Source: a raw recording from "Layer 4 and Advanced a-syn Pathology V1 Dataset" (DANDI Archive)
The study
Alpha-synuclein preformed fibrils, which seed Lewy-like aggregates, were injected into mouse primary visual cortex (V1). Neuronal calcium was then imaged in vivo, in layer 4 at 3-6 months and in other mice at an advanced stage. The files do not say whether this mouse got fibrils or was a control.

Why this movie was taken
It is one of many recordings made to follow V1 activity, and was not chosen for its content. It shows a live Scnn1a-Cre:GCaMP8s mouse, 5 months after injection, by two-photon imaging. GCaMP8s, mainly in layer 4 excitatory neurons, brightens when they fire; it does not label aggregates. The run is labelled DG, read as drifting gratings; stimulus times are not stored. Left: fluorescence, fixed contrast. Right: same field, dF/F above each pixel's 30th percentile in the clip, black 0% to white +78%; decreases are not shown, fine speckle is noise and embossed edges are tissue motion. Raw rate 10 Hz; frames 738-1337 of 1500, averaged in fours (0.4 s per frame, 150 frames, 0-59.6 s), rigidly aligned and smoothed. Averaging blurs fast events. No bleaching correction; spatial scale not recorded; the picture may be rotated or mirrored.

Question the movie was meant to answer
Which labelled cells change in fluorescence during the visual stimulation run, when, how strongly, and are the changes shared between cells?

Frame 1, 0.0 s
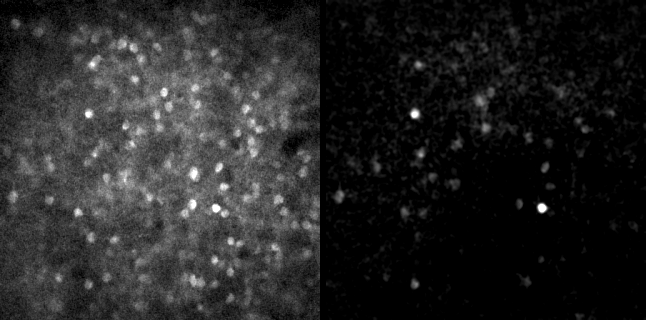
The neurons here are mainly layer 4 excitatory cells of mouse V1, seen as scattered GCaMP8s-labelled somata in a haze that is probably neuropil and out-of-focus cells; the dark gaps are probably blood vessels. In other work, these cells receive visual input from the thalamus, amplify it through local recurrent excitation under inhibitory control, and pass it mainly to layer 2/3. Spikes open voltage-gated calcium channels, and GCaMP8s reports the calcium that enters, outlasting the spikes themselves. Drifting gratings normally recruit only the cells tuned to the current orientation and direction, so the run probes who responds and whether they respond together. Seeded alpha-synuclein could disturb that, but this mouse's treatment is unknown.

The clip opens mid-recording, so this is not necessarily a pre-stimulus state. Activity is sparse: two well-separated neurons reach the top of the dF/F scale, probably during or just after spike bursts, while a dozen or more others are modestly raised and most labelled cells sit near their floor. Several somata bright in raw fluorescence barely register in dF/F, so their brightness probably reflects expression level, resting calcium or steady firing. Nothing yet indicates a population-wide event.

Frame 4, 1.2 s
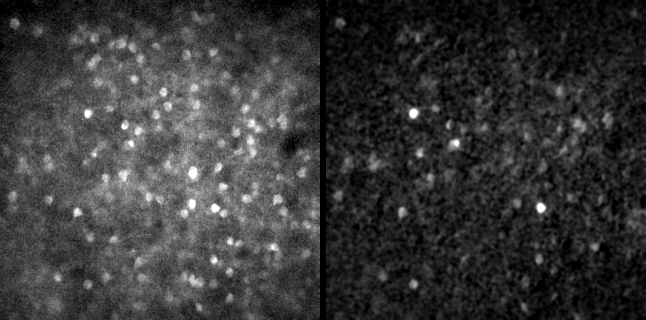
The active set is turning over while a weak signal rises across the field. The two strongly active neurons stay at the top of the dF/F scale for all 1.2 s. Since GCaMP8s usually decays within hundreds of milliseconds (PMC10060165), they are probably still firing, although the display ceiling could hide a partial decline. At 0.8 s two nearby neurons on the side of the first active cell brighten together. One, already raised at 0.0 s, is fading by 1.2 s while the other strengthens to near the ceiling, suggesting a brief burst versus longer firing. Meanwhile the small upper-central group fades.

From 0.8 s the haze between somata also brightens, more widely by 1.2 s. This is probably calcium in labelled dendrites and axons as shared excitatory drive rises, perhaps from a grating or arousal; in mouse layer 2/3, neuropil fluctuations independent of the stimulus are coherent across at least 200 µm (PMC5519560). The lumen of the dark gap brightens much less than the tissue, which argues against uniform stray light. Tissue shifts slightly at 1.2 s, so motion could contribute. Most somata do not follow strongly, so this is not yet population-wide firing.

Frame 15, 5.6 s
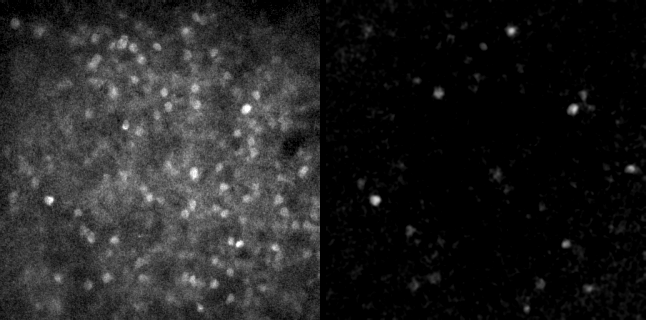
Layer 4 has handed activity from one small set of neurons to another, while the shared background rise has come and gone. At 2.0 s the active set widens to more than a dozen scattered somata above a raised haze. By 3.2 s most have dropped out, and the first strongly active cell has fallen to about half; it is off soon after 4.4 s, and the second fades on a similar course from about 3.6 s. A neuron lower on the first cell's flank turns on by 2.8 s and stays high through 5.6 s, probably by repeated firing. Its neighbour flares only around 3.6 to 4.0 s, an upper neuron joins at 3.6 s, and others join at 4.4 and 4.8 s, including a distant lower cell. Such staggered onsets and durations argue against one common burst; changing stimulus tuning or spontaneous firing could explain them.

The haze lasts until about 5.2 s and is near its floor by 5.6 s, with a few cells still active, so somatic firing does not require it. Tissue motion blurs cells from 2.8 to about 5 s, so some sudden losses may be focus shifts. If the mouse moved, arousal could have contributed to the haze.

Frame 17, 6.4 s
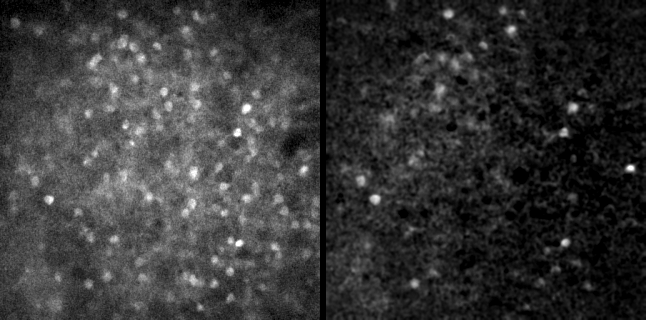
A second shared rise has begun, and layer 4 is now both holding earlier activity and recruiting new neurons. Several cells bridge the change: the persistent flank neuron stays strongly raised, probably still firing, while one near the opposite edge climbs to near the top of the dF/F scale. By 6.4 s the flank neuron's neighbour has strengthened, a neuron beside the dark gap turns on, and several upper cells brighten.

The haze is faint at 6.0 s and widespread by 6.4 s, strongest across the upper and flank neuron's side. This fits shared synaptic drive or arousal engaging labelled processes, but a visual cause cannot be assigned. Some bright somata remain as dark holes within it, including the large central one, so they do not share the rise. Because other somata appear or dim in raw fluorescence as the haze arrives, a focus shift may contribute, and some new "responders" may be cells moving into the plane.

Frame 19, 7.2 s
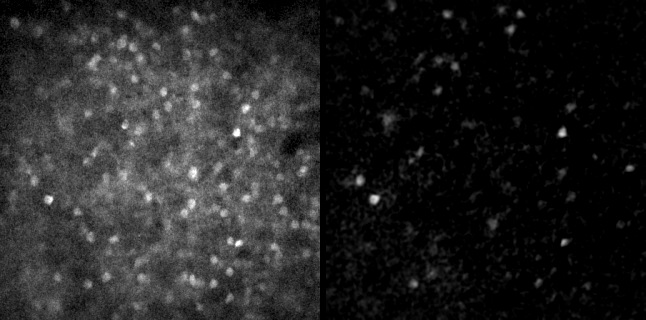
The second shared rise is ending, and layer 4 is returning to a sparse set of active neurons. The haze thins by 6.8 s and is mostly gone by 7.2 s, so this rise, like the first, is brief. Many somata fade with it: the upper cells weaken, and the strongly active cell near the opposite edge stays high at 6.8 s but is dim by 7.2 s, a drop fast enough to fit GCaMP8s decay after firing stops.

Other neurons keep their own timing. The flank neuron remains near the top, now for over 4 s, probably through continued firing. Its neighbour and a small central pair peak at 6.8 s, after the haze has begun falling. Of two close cells near the dark gap, one fades while the other strengthens. Shared input may therefore set a weak common background, while tuning and local circuitry probably determine who fires. Slight distortion of some somata suggests motion contributes to the smaller changes.

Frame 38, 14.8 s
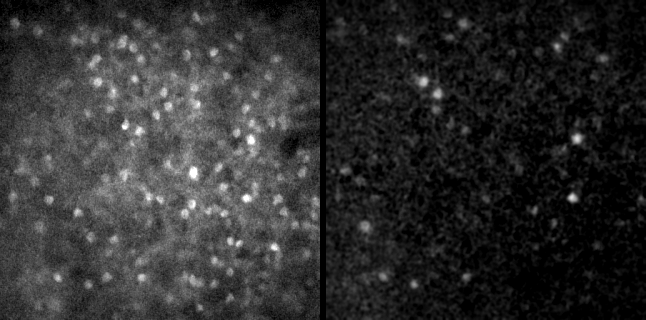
After the second shared rise, layer 4 falls almost silent and then rebuilds a sparse active set from different neurons. By 8.4 s the persistent flank neuron is near its floor yet still visible in raw fluorescence, so its firing has probably stopped. A slight tissue offset then may exaggerate the lull.

Activity returns abruptly at 8.8 s with a weak shared rise. A neuron beside the dark gap, next to the one active earlier, turns on then, reaches the display ceiling by 10.4 s and is still raised at 14.8 s. About 6 s of elevation implies repeated firing, perhaps to a preferred grating. An upper neuron is strong around 9.6 to 10.4 s, and a distant lower neuron reaches the ceiling at 10.8 to 11.2 s, then falls by about half. The large central soma, silent during the second rise, responds modestly at 11.2 s, so it is not unresponsive.

By 14.8 s two adjacent upper neurons brighten together and another appears below the gap; shared tuning or local excitation could link the pair. Brief haze rises come at 8.8, 10.4 to 11.2 and 14.4 s, the last nearly as strong as the second rise. The gap neuron stays high across the quiet moments between them, so its firing does not depend on shared drive.

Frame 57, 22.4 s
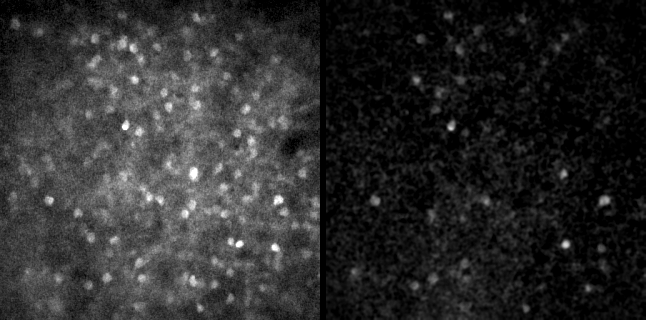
Layer 4 reactivates part of its opening set, then passes activity to other neurons across two shared rises. The upper pair is quiet by 16.0 s, when the first strongly active neuron of the clip is back at the display ceiling. It stays there from 15.6 to 18.0 s and still glows at 18.4 s, fitting repeated firing. At 16.4 to 16.8 s a brief, sharply focused haze rises as several distant neurons join it, including the neighbour that fired with it near 1 s. A common input or shared tuning could reassemble such a group; local motion could not easily pick out the same scattered cells. The neuron beside the dark gap dips at 15.6 s, recovers strongly by 18.0 s and is nearly off by 20.0 s, so its long response probably contains separate bouts of firing.

Haze is widespread again at 18.4 s, dips, returns mainly in the lower field at 19.6 to 20.0 s and is gone by 20.4 s. Shared input or arousal could drive it, but embossed somata show that tissue motion contributes. As the first neuron fades, two flank neighbours and the distant lower cell seen weakly at 4.8 s turn on; the lower cell stays strong through 22.4 s, outlasting the haze. A small upper soma and a cell below the gap then join, on their own timing.

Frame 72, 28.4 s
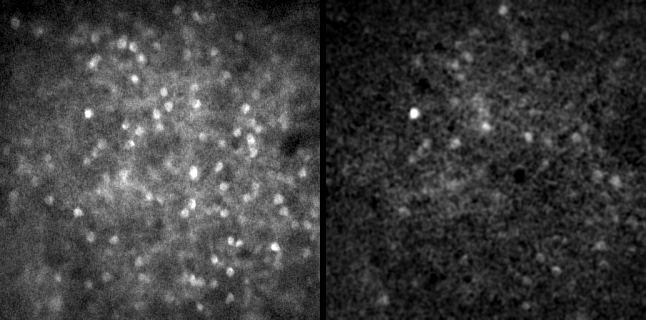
Layer 4 moves from a few independently firing neurons into two further shared rises, between which the first strongly active neuron fires again. At 23.2 s two neighbouring upper neurons and the cell below the gap reach or approach the display ceiling. The upper two fade by 24.4 s, fitting a short burst, while the cell below the gap declines unevenly until about 26.4 s. The small upper soma nearly switches off at 23.6 s, rebounds to the ceiling at 24.8 to 25.2 s and is weak by 26.4 s, probably two bouts of firing.

Haze is up from 25.6 s, and at 26.4 s a local upper group becomes active, led by one strong neuron; similar tuning or local excitation could link them. The haze collapses by 26.8 s and returns by 28.4 s. The first strongly active neuron turns on within the first of these rises, stays raised across the lull and reaches the ceiling by 28.0 s, brightening in raw fluorescence too, so its firing outlasts the haze. Some of its earlier companions are raised again by 28.4 s, a third joint appearance. The large central soma again stays dark within the haze. Arousal or shared synaptic input could drive these rises; focus stays good, so motion is an unlikely main cause.

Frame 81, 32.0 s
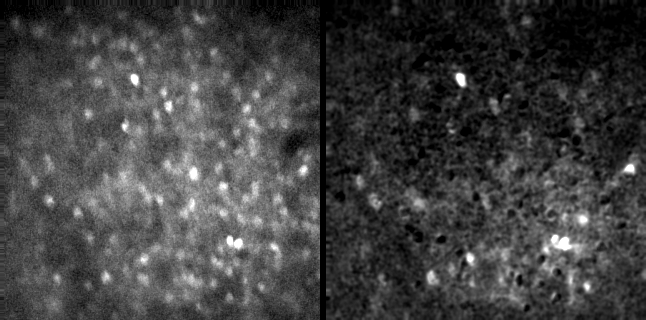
Layer 4 passes from one sustained responder to another, then abruptly gains a regional rise. The first strongly active neuron stays at or near the display ceiling through 30.8 s, probably by repeated firing, and has fallen to about half by 31.2 s. The haze persists to 29.6 s, when two neighbouring lower cells flare, and thins by 30.0 s. The upper neuron that led the local group at 26.4 s turns on by 30.8 s and is still at the ceiling at 32.0 s, an onset with only modest shared background.

Between 31.2 and 32.0 s, haze spreads through the lower region on the dark-gap side. There the distant lower cell active near 20 s jumps almost to the ceiling at 31.6 s, just as the first neuron fades; that handover was also seen near 20 s. Its adjacent partner follows only at 32.0 s, with another cell nearby and the edge cell below the gap also strong. Similar tuning or local recurrent excitation could link the two, but they do not start together. Stretched somata and new dark holes show marked tissue motion, so weaker changes and the partner's single-frame peak are unreliable. Movement-related arousal could connect the motion and the rise, but behaviour is not recorded here.

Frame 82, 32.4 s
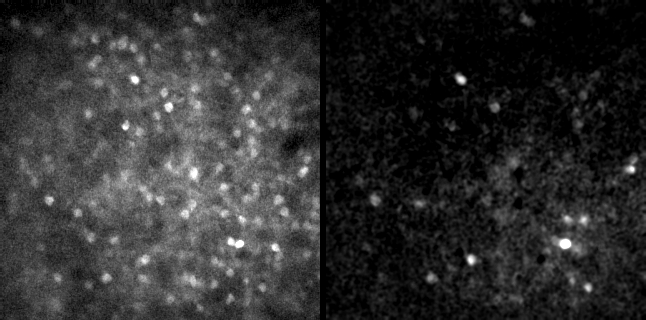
The regional rise falls to less than half within 0.4 s, leaving layer 4 with a few independently active neurons. The lower haze drops to a modest residue as somata regain round, sharper outlines, so tissue motion probably inflated the rise; a brief synaptic or arousal-related component could also have decayed.

The lower cell of the adjacent pair stays at the dF/F ceiling and bright in raw fluorescence, which supports real firing. Its partner drops to about half scale while remaining visible in place: it may have fired briefly, or its bright soma may have shifted onto normally dim pixels at 32.0 s. A second strong lower neuron and the edge cell below the gap also outlast the haze, while two close cells near the pair are raised. The sustained upper neuron weakens but remains active, and the large central soma stays dark, so individual timing again prevails over shared drive.

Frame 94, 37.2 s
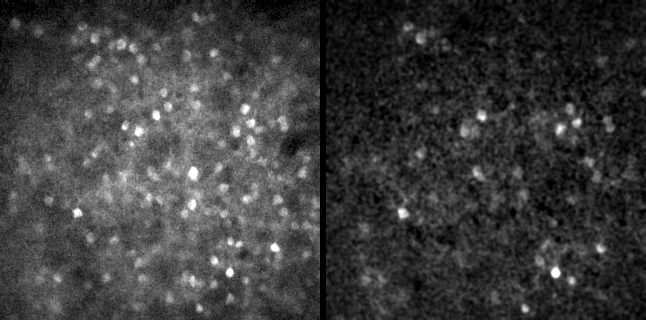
Layer 4 passes activity through overlapping but separately timed neurons during a mostly quiet period, then enters another shared rise. The sustained upper neuron fades by 34.0 s. The bright member of the adjacent pair leaves the ceiling by 34.8 s and is weak by 36.0 s, while a close lower neuron turns on at 33.2 s, reaches the dF/F ceiling and is still there at 37.2 s. Four seconds of elevation suggests repeated firing, and the staggered timing argues against one common burst.

Another handover occurs near the dark gap: one neuron peaks at 34.8 to 35.2 s, a neighbour at 35.2 s, and as the first fades others beside it strengthen by 37.2 s.

The haze is low from 33.6 to 36.8 s apart from weak rises at 34.4 and 35.2 s, then spreads across most of the field at 37.2 s as scattered neurons brighten. Several also brighten in raw fluorescence and the image stays sharp, supporting real calcium increases. Common synaptic drive or arousal could underlie this rise. The large central soma is now raised rather than dark, so its exclusion from these rises is not fixed.

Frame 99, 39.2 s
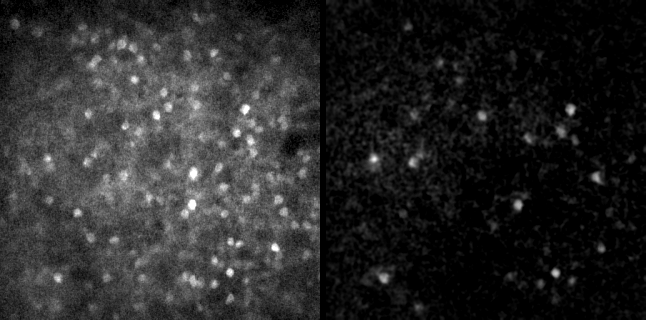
Layer 4 hands activity to a new scattered set of neurons as the shared rise ends and a second, briefer one passes. The haze thins by 37.6 s and is nearly gone by 38.0 s. It returns across most of the field at 38.8 s and by 39.2 s persists only weakly, mainly in the upper region away from the dark gap.

Individual neurons keep separate schedules. The long-active lower neuron stays near the ceiling until about 38.4 s, then declines, ending over 5 s of strong elevation. Another bright neuron toward the opposite flank fades from 38.0 s and is almost off by 39.2 s. Farther up that flank, a neuron turns on at 37.6 s, dips at 38.4 s and rebounds at 38.8 s, fitting two bouts of firing.

The rebound coincides with the haze, as do strong rises in a cell below the large central soma and one near the dark gap. Both outlast the haze and brighten in raw fluorescence. Common drive may therefore have helped trigger firing in a few cells, although slight motion could add to the haze.

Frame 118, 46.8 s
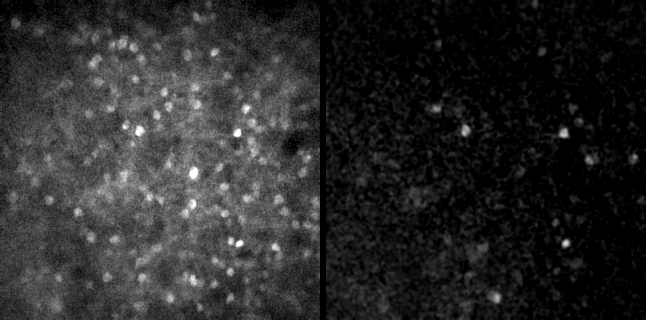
Layer 4 reassembles an earlier group during one shared rise, passes through a second, then falls almost silent and rebuilds a small active set. At 40.4 s haze covers the field and the cell below the large central soma reaches the ceiling. The first strongly active neuron turns on at 40.0 s and nears the ceiling at 40.4 s, together with the neighbour that joined it near 1 and 17 s, its fourth bout with some of the same companions. By 41.6 s the haze is gone, yet these cells and several upper neurons remain raised, so their calcium outlasts the shared signal.

Haze returns by 43.2 s with few strong somatic responses, chiefly one upper neuron, and is patchy at 44.4 s. Embossed, stretched somata show marked motion, so this rise is weak evidence for common synaptic drive or arousal.

As the first neuron fades, the distant lower cell that followed its bouts near 20 and 31.6 s turns on at 44.0 s. A cell beside it brightens too but is off by 44.8 s. The lower cell stays bright in sharp raw images through 46.8 s, when most of the population is near its floor, probably by repeated firing. The recurring order fits similar successive stimuli or an internally generated sequence. The large central soma is modestly raised in the lull. By 46.8 s separate upper, dark-gap and lower neurons have turned on with little haze, fitting cell-specific tuning or spontaneous firing.

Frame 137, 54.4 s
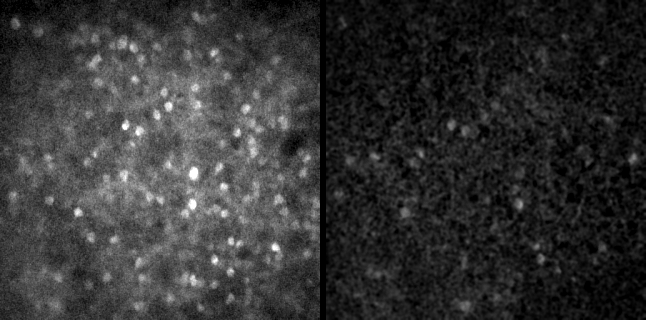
Layer 4 drops from a scattered active set to near silence, then passes through a cluster of shared rises, a second lull and a weaker rise. The upper neuron active at 46.8 s peaks at the ceiling at 47.2 s, and by 48.0 s it, the dark-gap neurons and the lower neurons are at or near their floor, so their firing has probably stopped or slowed sharply.

The large central soma is raised from 48.4 to about 50.4 s, strongest at 49.6 s during a weak haze rise, and again at 52.0 s with little haze. It stays raised between the haze peaks, so it probably has its own input or tuning, although it is not excluded from shared rises. The adjacent upper pair is active together by 49.6 s and one member reaches the ceiling at 50.0 s, before haze covers the field at 50.4 s; the shared rise therefore did not start their firing. One pair member had fired without its partner at 46.8 s, so similar tuning or local excitation may link them without locking them together. A nearby neuron joins at 50.0 s and fades gradually through 53.2 s, when the field is almost quiet.

The pair brightens modestly again at 53.6 to 54.0 s, and by 54.4 s weak haze returns with the cell below the central soma and a few others. Arousal or common synaptic drive could explain this; small focus shifts are less likely because the image stays sharp.

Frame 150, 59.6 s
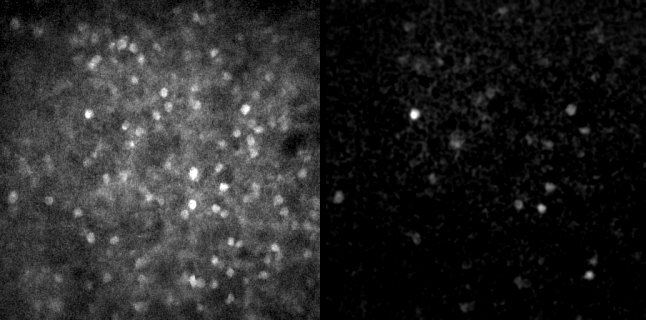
Layer 4 passes through a brief shared rise and a near-silent spell, then ends the clip by reassembling much of its opening set. The haze is gone at 55.2 s, returns at 56.0 s with a neuron at the far flank edge and another near the dark gap, and has collapsed by 56.4 s. A weaker rise follows at 57.6 s and another at 59.2 s, with sharp focus.

At 57.6 s the first strongly active neuron of the clip returns almost to the dF/F ceiling, bright in raw fluorescence too, and remains strongly raised through 59.6 s, probably by repeated firing. This is its fifth bout. Several scattered companions from earlier bouts rise with it, including the neuron just below the adjacent upper pair, which flares at 57.6 to 58.0 s and is weak by 58.8 s. The pair itself is dark then, so neighbours need not fire together. The second cell that dominated at 0.0 s is also modestly raised by 59.2 s, having stayed out of the intervening bouts. Nearer the dark gap, one neuron peaks at 58.8 s as others strengthen by 59.6 s.

Across the clip, firing is sparse and staggered, but some groups recur. Without stimulus times, recurrence driven by a repeated grating and spontaneous recurrence cannot be separated.

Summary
Layer 4 neurons normally relay thalamic visual input, amplified by recurrent excitation and limited by inhibition. GCaMP8s reports the calcium that enters when they fire. Over 59.6 s, small, scattered sets of these neurons took turns being active, and some sets returned. One neuron that dominated at 0.0 s was active again at about 15.6 to 19, 26.4 to 31, 40 to 42.4 and 57.6 to 59.6 s, with many of the same companions. A distant lower neuron became active as each of the first four bouts ended, near 4.8, 19.6, 31.6 and 44.0 s. Others had their own times: a flank neuron from 2.8 to about 7.6 s, a cell beside the dark gap from 8.8 to about 19 s with dips, and another lower neuron from 33.2 to 38.8 s. Such long elevations probably reflect repeated firing; briefer flares fit short bursts. Weak, widespread rises, about 10 to 14% in the tissue between somata, came and went, clearest near 2.0, 18.4, 28.4, 32.0, 37.2, 38.8, 50.4 and 56.0 s, with near-silent intervals around 8.4, 48 and 53 s. Shared drive or arousal could raise neuropil calcium. Motion accompanied some rises (about 3, 18.4, 32 and 44 s), but others came in sharp focus. The vessel lumen rose much less than the tissue, so uniform stray light is unlikely.

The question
Partly answered. Dozens of labelled neurons change, usually a few strongly at once. About 19 reach the +78% display ceiling, so their true peaks are unknown; many others rise modestly. Timing is staggered between cells: compare the different leading cells at 0.0, 7.2 and 39.2 s. Two kinds of sharing appear. Weak background rises span much of the field, and in sharp frames about twice as many somata stand out during them as in quiet frames. A scattered group also recurs with the first strong neuron: its ten best-matched companions, chosen without a given bout, averaged 10 to 14% dF/F above local background in that bout and about 1% elsewhere. Decreases are hidden, and without stimulus times the movie cannot show which changes were driven by gratings. It also cannot show any alpha-synuclein effect.

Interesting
1. The recurring group spans much of the field and is followed by activity in the same lower neuron about 4 s later. A grating sequence could reactivate similarly tuned cells in order, or a spontaneous ensemble could recur; ensembles occur in both conditions in mouse visual cortex (PMC8376248). A run labelled spontaneous, from another mouse, also shows recurring population patterns and shared rises, so neither requires gratings. The recurrence is clear, its cause uncertain, and the repeated order rests on only four bouts. Test: align to stimulus times and compare with darkness recordings of this mouse.

2. The large central soma stays bright and is a dark hole in some shared rises, as at 28.4 s, yet is raised in others, as at 37.2, 50.4 and 56.0 s. Its bright baseline shrinks any added haze proportionally, and its own firing probably sets the rest. High resting calcium or expression could be responsible for the baseline. Moderate confidence. Test: neuropil-corrected traces, lifetime calcium imaging and later histology.

3. Shared rises sometimes coincide with tissue motion. Movement-related arousal could cause both, or focus shifts could mimic calcium. The sharp-focus rises make motion alone an unlikely explanation for all of them. Low confidence in the cause. Test: record running and pupil size alongside a calcium-insensitive red marker.

